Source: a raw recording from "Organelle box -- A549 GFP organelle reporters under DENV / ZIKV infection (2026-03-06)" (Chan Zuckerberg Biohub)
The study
Live A549 human lung adenocarcinoma cells, each well carrying one GFP-tagged organelle marker, were imaged in 3D every 6 h on a spinning-disk confocal under four conditions: two uninfected replicate wells, Dengue virus and Zika virus.

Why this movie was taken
It is one of 17 uninfected control fields (wells A4 and B4) for the ATG101 marker, to compare with 9 Dengue and 8 Zika fields. This field is from well B4; no virus was added. It was not chosen for what it shows and may be uneventful. Left panel: GFP-tagged ATG101, a marker for autophagosome formation sites, as a maximum projection that may not span the whole cell depth; gamma 0.7, fixed contrast, brightest parts can saturate. Right panel: label-free phase of the same field, one plane, reconstructed from brightfield. 0.353 µm per pixel. Only 4 frames, at 0, 6, 12 and 18 h after the first; cells can move, divide or detach unseen between frames. Bleaching, drift and focus are not corrected. There is no separate nuclear or membrane channel. Fields of one well may overlap and are not independent replicates.

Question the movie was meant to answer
Without virus, how is the ATG101 signal distributed in the cells, and do it, cell shape or cell coverage change over 18 h?

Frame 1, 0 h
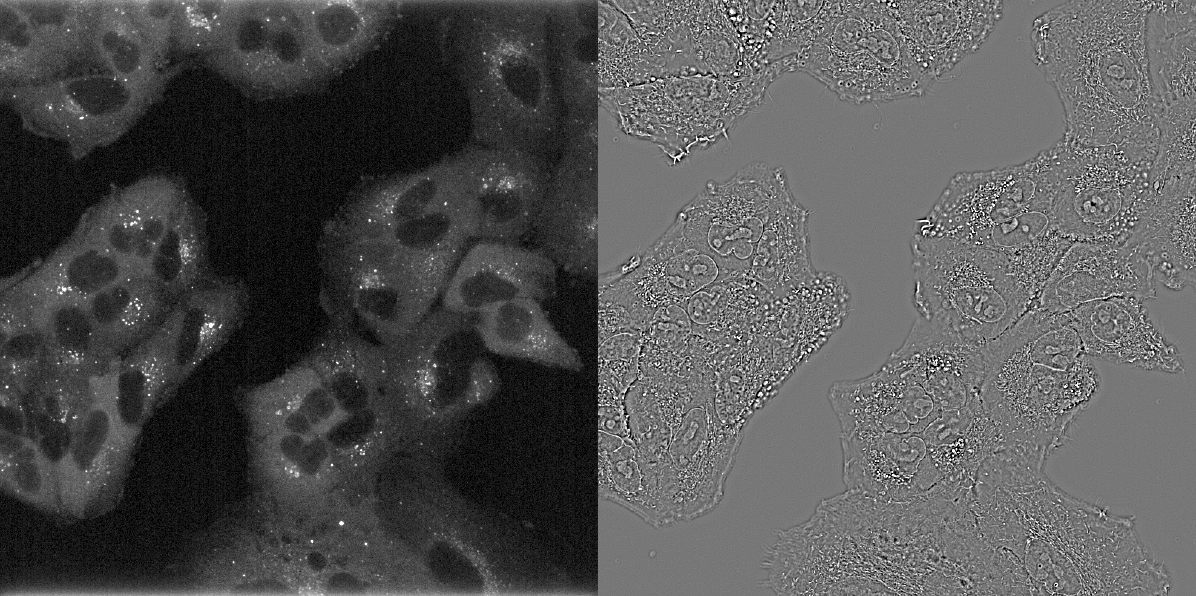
ATG101 belongs to the ULK1 complex, with ULK1, ATG13 and FIP200, and helps stabilise ATG13. In other cells, active mTORC1 in good nutrient conditions restrains this complex and leaves it largely dispersed; starvation or stress gathers it at ER-associated sites where autophagosomes begin. These uninfected A549 cells set the baseline for asking whether Dengue or Zika virus alters that machinery.

At the start, most ATG101 is dispersed through the cytoplasm and largely kept out of the nuclei, which appear as dark ovals. Many cells also hold a cluster of puncta beside one face of the nucleus, with fewer scattered outward. Some puncta are probably initiation sites under basal autophagy, but their juxtanuclear crowding resembles the Golgi–centrosome region where lysosomes collect, so tagged protein in lysosomes or autofluorescence could contribute. One time point cannot measure autophagic flux. The diffuse level varies between neighbours, probably through differences in expression or cell thickness.

The cells are spread and attached in epithelial islands, with thin free margins facing open substrate, so they have room to grow or migrate. Several contain grouped or lobed nuclei, seen in both channels, perhaps from earlier failed divisions. No cell is clearly rounded for mitosis or visibly dying.

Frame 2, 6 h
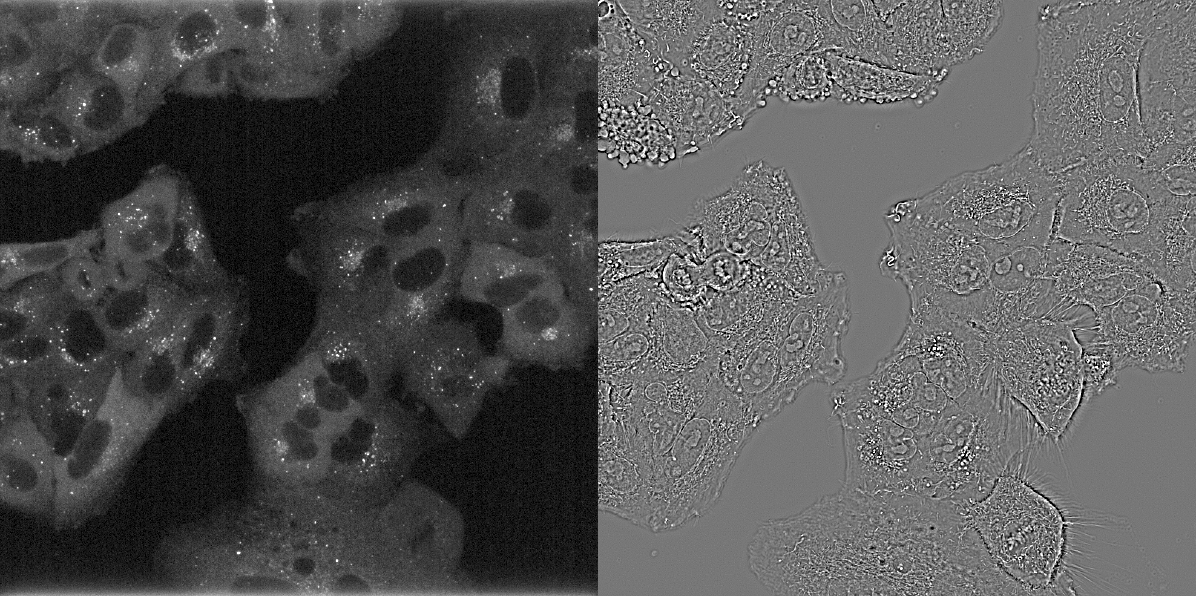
Cells in this uninfected field are dividing. In the left island two small, rounded cells sit side by side, each with a narrow, dark zone lying roughly across the line between them. That fits late telophase or cytokinesis, with compact chromatin excluding ATG101. Both keep diffuse ATG101, and one has a few puncta beside its dark zone.

A second division is probably under way at the right island's lower edge. The lower of two cells there has pulled in its margin, leaving fine retraction fibres on the substrate, and its oval nucleus and flanking bright puncta have given way to a bar about 12 µm long that excludes ATG101, as a metaphase plate would. In other cells, CDK1 has focal adhesions dismantled at mitotic entry, leaving such fibres (PMC9106588), and early autophagy puncta are repressed until division ends (PMC7138195). Its neighbour also retracted and shows no clear nuclear outline, but keeps scattered puncta; mitosis there is only possible.

The left island's tip has come within about 2 µm of the right island, or touches it; elsewhere the channel stays open. One cell on the upper island is covered in blebs, yet the nucleus and ATG101 puncta beneath look intact.

The grouped nuclei persist, so they are not a brief mitotic stage; differing diffuse ATG101 around them suggests at least two cells share the group. Recruitment is not field-wide.

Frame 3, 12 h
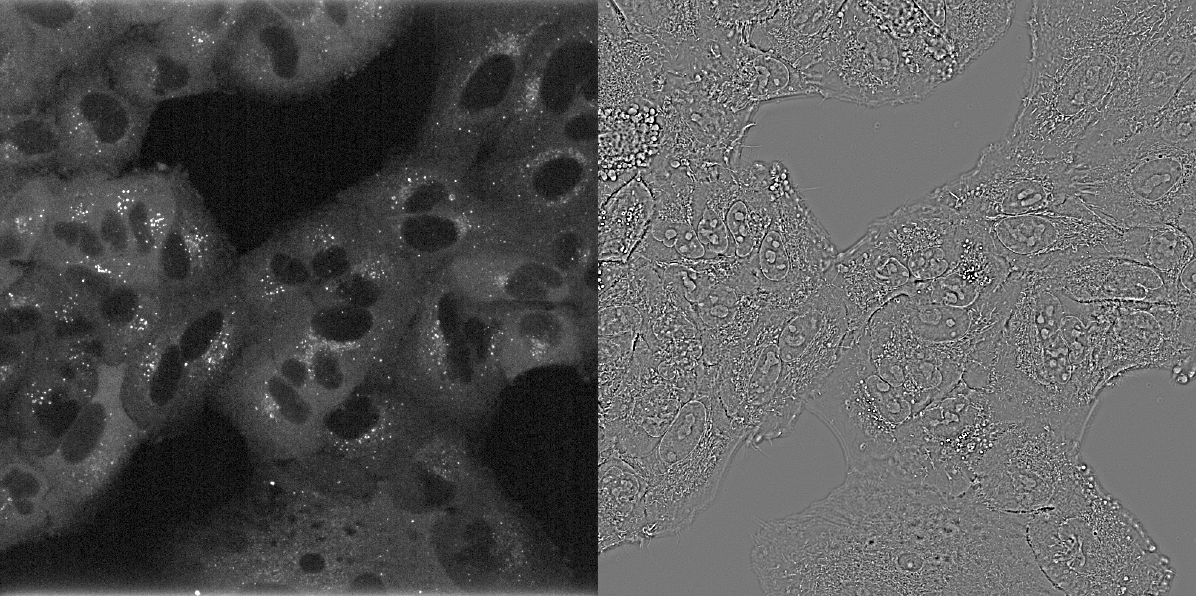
The separate islands are merging as their margin cells spread and migrate into open substrate. The left island now meets the right one along a broad front and touches the upper island, so cell coverage climbs from about 78 to 85%, and the gap breaks into smaller openings. The gain exceeds the roughly five points of the first six hours, when retracting cells offset some of the advance. Smooth concave margins beside the new bridge suggest edges under tension, perhaps from actin, which is not labelled here.

The rounded pair is gone; the daughters have probably flattened among the cells nearby, where several nuclei now lie in a row, though identities cannot be traced. The retracted cells at the right island's lower edge have respread and lost most retraction fibres. Where the lower one held its bar of chromatin, two nuclear areas now lie and bright puncta have returned, as expected if it divided and resumed autophagy. One of the two is irregular, with coarse strands and only a partial outline, so a misshapen nucleus after faulty segregation, a stalled mitosis or another dividing cell remains possible.

ATG101 stays diffuse and excluded from most nuclei. Juxtanuclear puncta look brighter in some left-island cells, but their density across the field barely changes, so growing contact has not triggered obvious general recruitment.

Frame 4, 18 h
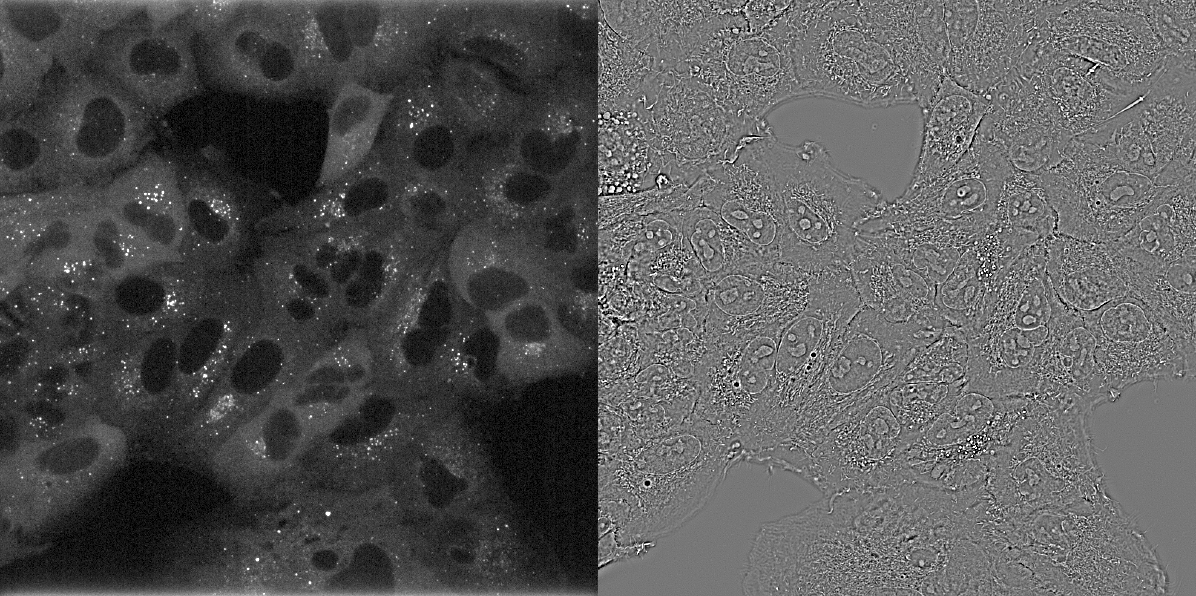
The islands are joining into a nearly continuous sheet as cells keep spreading and migrating into open substrate. The upper and right-hand islands now meet, turning the broad channel between them into a small enclosed opening, and the lower-left gap has narrowed too. The lower-right gap has hardly closed, so advance is local. Unseen divisions may add cells, but no clear mitosis is visible.

A compact, tapered cell with strong diffuse ATG101 now borders the upper opening. It probably migrated in, and its brightness may reflect high expression or thickness rather than autophagy, since it has few distinct puncta.

The paired elongated nuclei in the left island keep ATG101 clusters on their outer flanks, so this organisation persists for at least six hours, although individual puncta may have turned over. Other cells still differ widely in puncta. Across 18 h, coverage rises and contacts multiply, while ATG101 stays mainly cytoplasmic with juxtanuclear puncta. That baseline shows no obvious field-wide recruitment, but does not measure flux.

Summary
In fed cells, mTORC1 is known to restrain the ULK1 complex, which includes ATG101. Stress releases it to gather at ER-associated sites where autophagosomes start. These uninfected A549 cells are consistent with the restrained state: from 0 to 18 h ATG101 stays mostly diffuse in the cytoplasm and largely excluded from nuclei, with puncta crowded beside many nuclei. Some puncta are probably basal initiation sites, but not all need be tagged protein: in a control field from the other uninfected well, a cell with little diffuse ATG101 still holds many puncta, as autofluorescent granules would give.

Meanwhile the cells divide and rebuild an epithelial sheet. At 0 h they form islands separated by open substrate. By 6 h a rounded pair in the left island has probably just divided, and a retracted cell on the right island's lower edge is probably in metaphase, its bright puncta gone, as known mitotic repression of autophagy would predict (PMC7138195). By 12 h that edge has respread, probably after division, puncta have returned there, and the left island has joined its neighbours. By 18 h the upper and right-hand islands have met and only separate openings remain. Migration and spreading probably drive most of the closure, with some help from division.

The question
The movie answers this partly. All four frames show ATG101 mainly in the cytoplasm, with juxtanuclear puncta whose number and brightness vary widely between cells. Median diffuse signal over the cells stays within about 8% of its starting level. Density of the clearer puncta drifts from about 15 to 18 per 1000 µm², but a fainter threshold gives no net change, and the other two control fields checked show no common trend, so no shift in recruitment is established. Coverage rises from about 73 to 78, 85 and 92%. Shape changes are local: rounding and retraction at 6 h, then flatter cells with more contacts. Focus and bleaching are uncorrected, puncta cannot report flux, and one field cannot represent the well or the virus comparison.

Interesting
Multinucleated cells: grouped or lobed nuclei recur in all frames. The conspicuous group in the right island spans at least two cells, since diffuse ATG101 differs around its nuclei, but the brighter one still seems to hold about three. Failed cytokinesis, cell fusion or nuclear lobing could explain this. After the probable metaphase at 6 h, an irregular nucleus with coarse strands occupies that site at 12 h, perhaps from faulty segregation or a stalled mitosis. DNA and membrane labels with imaging every few minutes would show their origin.

Uneven diffuse ATG101: two adjoining cells at the right stay brighter than most neighbours in all four frames without obviously more puncta. They may be sisters sharing high expression, or simply thicker; identity across gaps is probable, not certain. A co-expressed volume marker and lineage tracking would separate these.

Dark cytoplasmic holes: the broad, flat cell region at the bottom contains round areas lacking ATG101 in every frame. The largest, about 7 µm across at 0 h and 9 µm at 18 h, is probably a small nucleus, because phase shows a ring with a nucleolus-like body inside from 6 h. The smaller ones may be vacuoles or lipid droplets. DNA, neutral-lipid and LAMP1 labels would distinguish them.

Blebbed cells: a bleb-covered cell first seen at 6 h on the upper island is probably the one still there at 12 and 18 h, with a normal-looking nucleus at that place. Similar cells occur in the other control fields, so blebbing needs no virus and is not by itself evidence of death.

